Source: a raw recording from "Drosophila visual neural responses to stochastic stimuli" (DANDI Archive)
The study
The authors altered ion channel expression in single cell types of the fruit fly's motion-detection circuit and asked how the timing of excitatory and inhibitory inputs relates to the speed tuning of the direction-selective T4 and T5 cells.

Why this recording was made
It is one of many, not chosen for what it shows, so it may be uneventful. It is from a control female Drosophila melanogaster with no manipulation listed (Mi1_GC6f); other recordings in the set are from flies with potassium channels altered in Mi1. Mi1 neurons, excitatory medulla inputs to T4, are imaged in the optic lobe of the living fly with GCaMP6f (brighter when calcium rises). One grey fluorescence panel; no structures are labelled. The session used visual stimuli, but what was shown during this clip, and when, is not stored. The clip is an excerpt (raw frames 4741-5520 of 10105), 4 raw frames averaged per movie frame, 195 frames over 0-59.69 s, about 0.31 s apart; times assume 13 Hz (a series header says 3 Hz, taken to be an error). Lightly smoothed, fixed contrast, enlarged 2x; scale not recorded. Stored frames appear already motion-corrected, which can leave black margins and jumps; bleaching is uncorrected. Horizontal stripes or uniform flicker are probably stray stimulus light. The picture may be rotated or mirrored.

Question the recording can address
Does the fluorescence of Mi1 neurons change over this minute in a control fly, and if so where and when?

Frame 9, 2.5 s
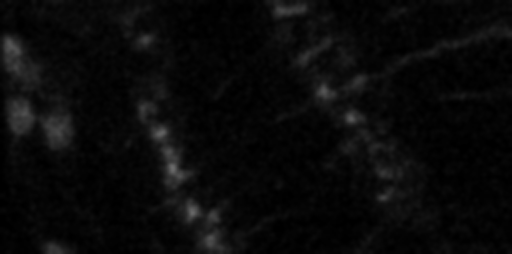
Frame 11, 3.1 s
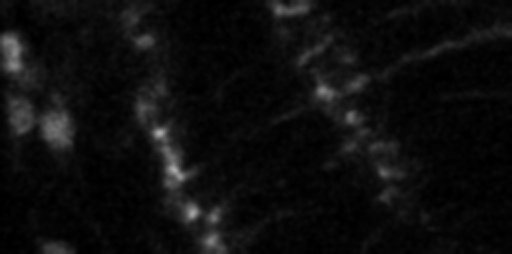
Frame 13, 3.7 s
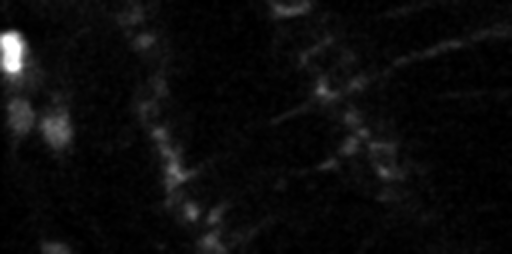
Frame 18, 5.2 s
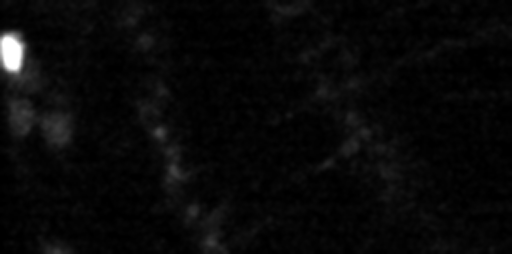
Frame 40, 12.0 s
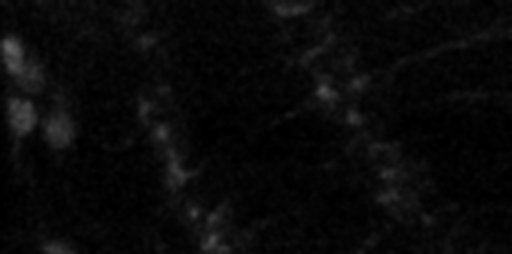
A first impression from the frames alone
Graded input, near-threshold surge: the edge cell surges on rises 1 and 3 only. Seen: the cell gains with every strong arbor rise, but clips only in rises 1 and 3. It is slight in rise 2, about 2.5-fold in rise 4, and below twofold in the initial peaks of rises 5 and 6. The surges start with the arbors, accelerate as the arbors begin to fade, and take seconds to clear. Inference: a regenerative process (voltage-gated calcium entry or store release) with a variable threshold. The weak response after the first surge could reflect a refractory or depleted state, although the moderate fourth response shows that any such refractoriness is not fixed. Mi1 somata are not expected to amplify a shared input this unequally. A stressed cell or off-target expression would also explain it.

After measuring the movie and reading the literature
Edge cell's surges shared by one column's arbor
One cell body at the image edge brightened more than six-fold in two of six rhythmic responses, and one arbor about 350 pixels away showed the same unequal pattern, so the surges probably belong to a whole nerve cell or its column, with the cause untested.

The cause cannot be tested here: the stimulus is not stored, and there is one surging soma with seven events in one fly.

About every ten seconds both arbor bands brighten, with nearly equal peaks in five of six rises. One soma at the image margin does not follow: it exceeds six-fold and clips in rises 1 and 3, reaches 2.8-fold in rise 4, stays under two-fold in rises 5 and 6 and barely responds in rise 2; an extra event at 45.8 s reaches 2.3-fold. None of the three other well-measured somata behaves like this. The first reader's description is accurate, including acceleration as the arbors fade. Slow clearance is ordinary: decay constants are alike after large and small events.

I asked whether anything else shares the inequality. One fibre and arbor about 350 displayed pixels away does. A region chosen from the first 20 s predicts the later soma residual at r 0.70, and at 0.75 where nothing clips, against at most 0.30 for shifted traces. Both sites in it favour rise 3 two-fold or more; 21 of 22 other sites do not. Seeding from the arbor leads back to the edge soma in three of three time segments. Clean patches show no leaked light. One cell is the likely reading, but the neurite between them was not traced.

The soma's lower pole never clips, and there the seven amplitudes form a graded series, 142 to 2301, that follows the arbor at Pearson 0.97. The apparent split into surges and non-surges is thus partly display clipping. This meets much of the reader's refutation condition, once the cell's probable own arbor replaces the population average, and argues against a soma-only event and a sharp threshold. Refractoriness is unnecessary, because rise 2 is weak in the population too.

Several results weigh against my reading. With the five unclipped events alone the core-arbor rank correlation is only 0.6. In the last half minute an adjacent site matches as well as the chosen arbor. Residual x-shift is larger at the surges, though far too small to matter. A late second phase in the arbor at 4.3 and 24.6 s, and a one-frame doubling in the soma, keep a whole-cell regenerative event possible. Local input to that column is slightly simpler and remains my preference, unproven.

Other movies hold three usable soma regions, none surging. The source paper could not be opened. The nearest opened work shows Tm3 cell-body calcium depends partly on the Cac channel; what remains new is one unevenly responding cell in an Mi1-labelled control.

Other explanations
1) Whole-cell regenerative event with variable threshold, about 25%. For: doubling in one frame at 24.3 s (1 of 2 surges; the other took two frames) and a late second phase in 2 of 2 surges. Against: 7 unclipped pole amplitudes are graded (142, 322, 489, 529, 1036, 2043, 2301) and scale with the arbor. Seven events cannot exclude bimodality.
2) Soma-confined store release or channel opening, about 8%. Against: shared by a distant arbor. Residual somatic amplification is possible (slope 1.7-1.95).
3) Refractory or depleted state, about 5%. Rise 2 is weak in the population too (left arbor 1578 v about 2200), so it is not needed; the later decline is n=1.
4) Stressed or off-target cell, about 10% (overlaps 1). Baseline returns to roughly 1400-1950 each time; identity not verified.
5) Motion, focus or processing artefact, below 3%. Residual x-shift at event peaks runs +1.4, +0.7, +2.1, -0.1, -1.4, -0.8, -1.5 px and is larger at both surges, with quiet-period r 0.36 to soma brightness but s.d. only 88 of 1564; this cannot give 6-fold changes. Clean patches, including same-row ones, show no leak (partial r -0.05 to 0.02).
Raw-data handling: display clipping hides peak heights and creates the apparent two-class split ('clips' or not); 4-frame averaging (0.31 s) limits onset timing; the 60 s excerpt limits the count to 7 events; 1 px smoothing may bleed soma into its pole. The recording is a single image plane, so the linking neurite may lie outside it. None of these explains the arbor's shared pattern.

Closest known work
Nearest opened: PMC5342825 (passages). GCaMP6f in Tm3, flash responses in arbors and cell body; loss of the Cac calcium channel reduces cell-body responses. Same: visually driven soma calcium in an ON medulla neuron with compartment differences. Differs: Tm3, flash stimuli, no cycle-selective surge of one cell in the passages read. Left as new: only that one cell in an Mi1-labelled control varies at least six-fold across cycles while other somata and nearly all arbor sites do not.
PMC13211874 (passages): Mi1 GCaMP6f flash responses, transient then plateau; C2 feedback sharpens timing and reduces gain. No single-cell surges in the passages read.
PMC8891015 (passages): patch recordings of Mi1; membrane potential follows luminance. No soma calcium events in the passages read.
PMC6079023 (passages): Mi1 calcium falls with L1 activation. No surges in the passages read.

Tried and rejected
Recovering core peaks from halo pixels (r 0.42-0.75, too noisy). Leaky-integrator models: linear from the own arbor R2 0.85, from the bands 0.25-0.31; the power-law version (R2 0.98) had exponent 4.5 and predicted 24,000-31,000 in clipped frames, so it is not evidence. Scattered light (clean patches flat; an earlier 'background' patch rose because it contained the neurite). Half-decay from clipped peaks (3.1 s) discarded. Correction to my own first draft: the shifted-trace maximum of 0.56 came at a 16-frame (4.9 s) shift, which is not near zero lag, and the arbor is about 350, not 300, displayed pixels away. The lag test did not separate which leads (r 0.75 at 0 and 0.74 at +1 frame). Pixels below y 90 on the soma side lose the match (Spearman 0.64 at y 96, a neighbouring cell). Ten searches found no report of such events in Mi1.

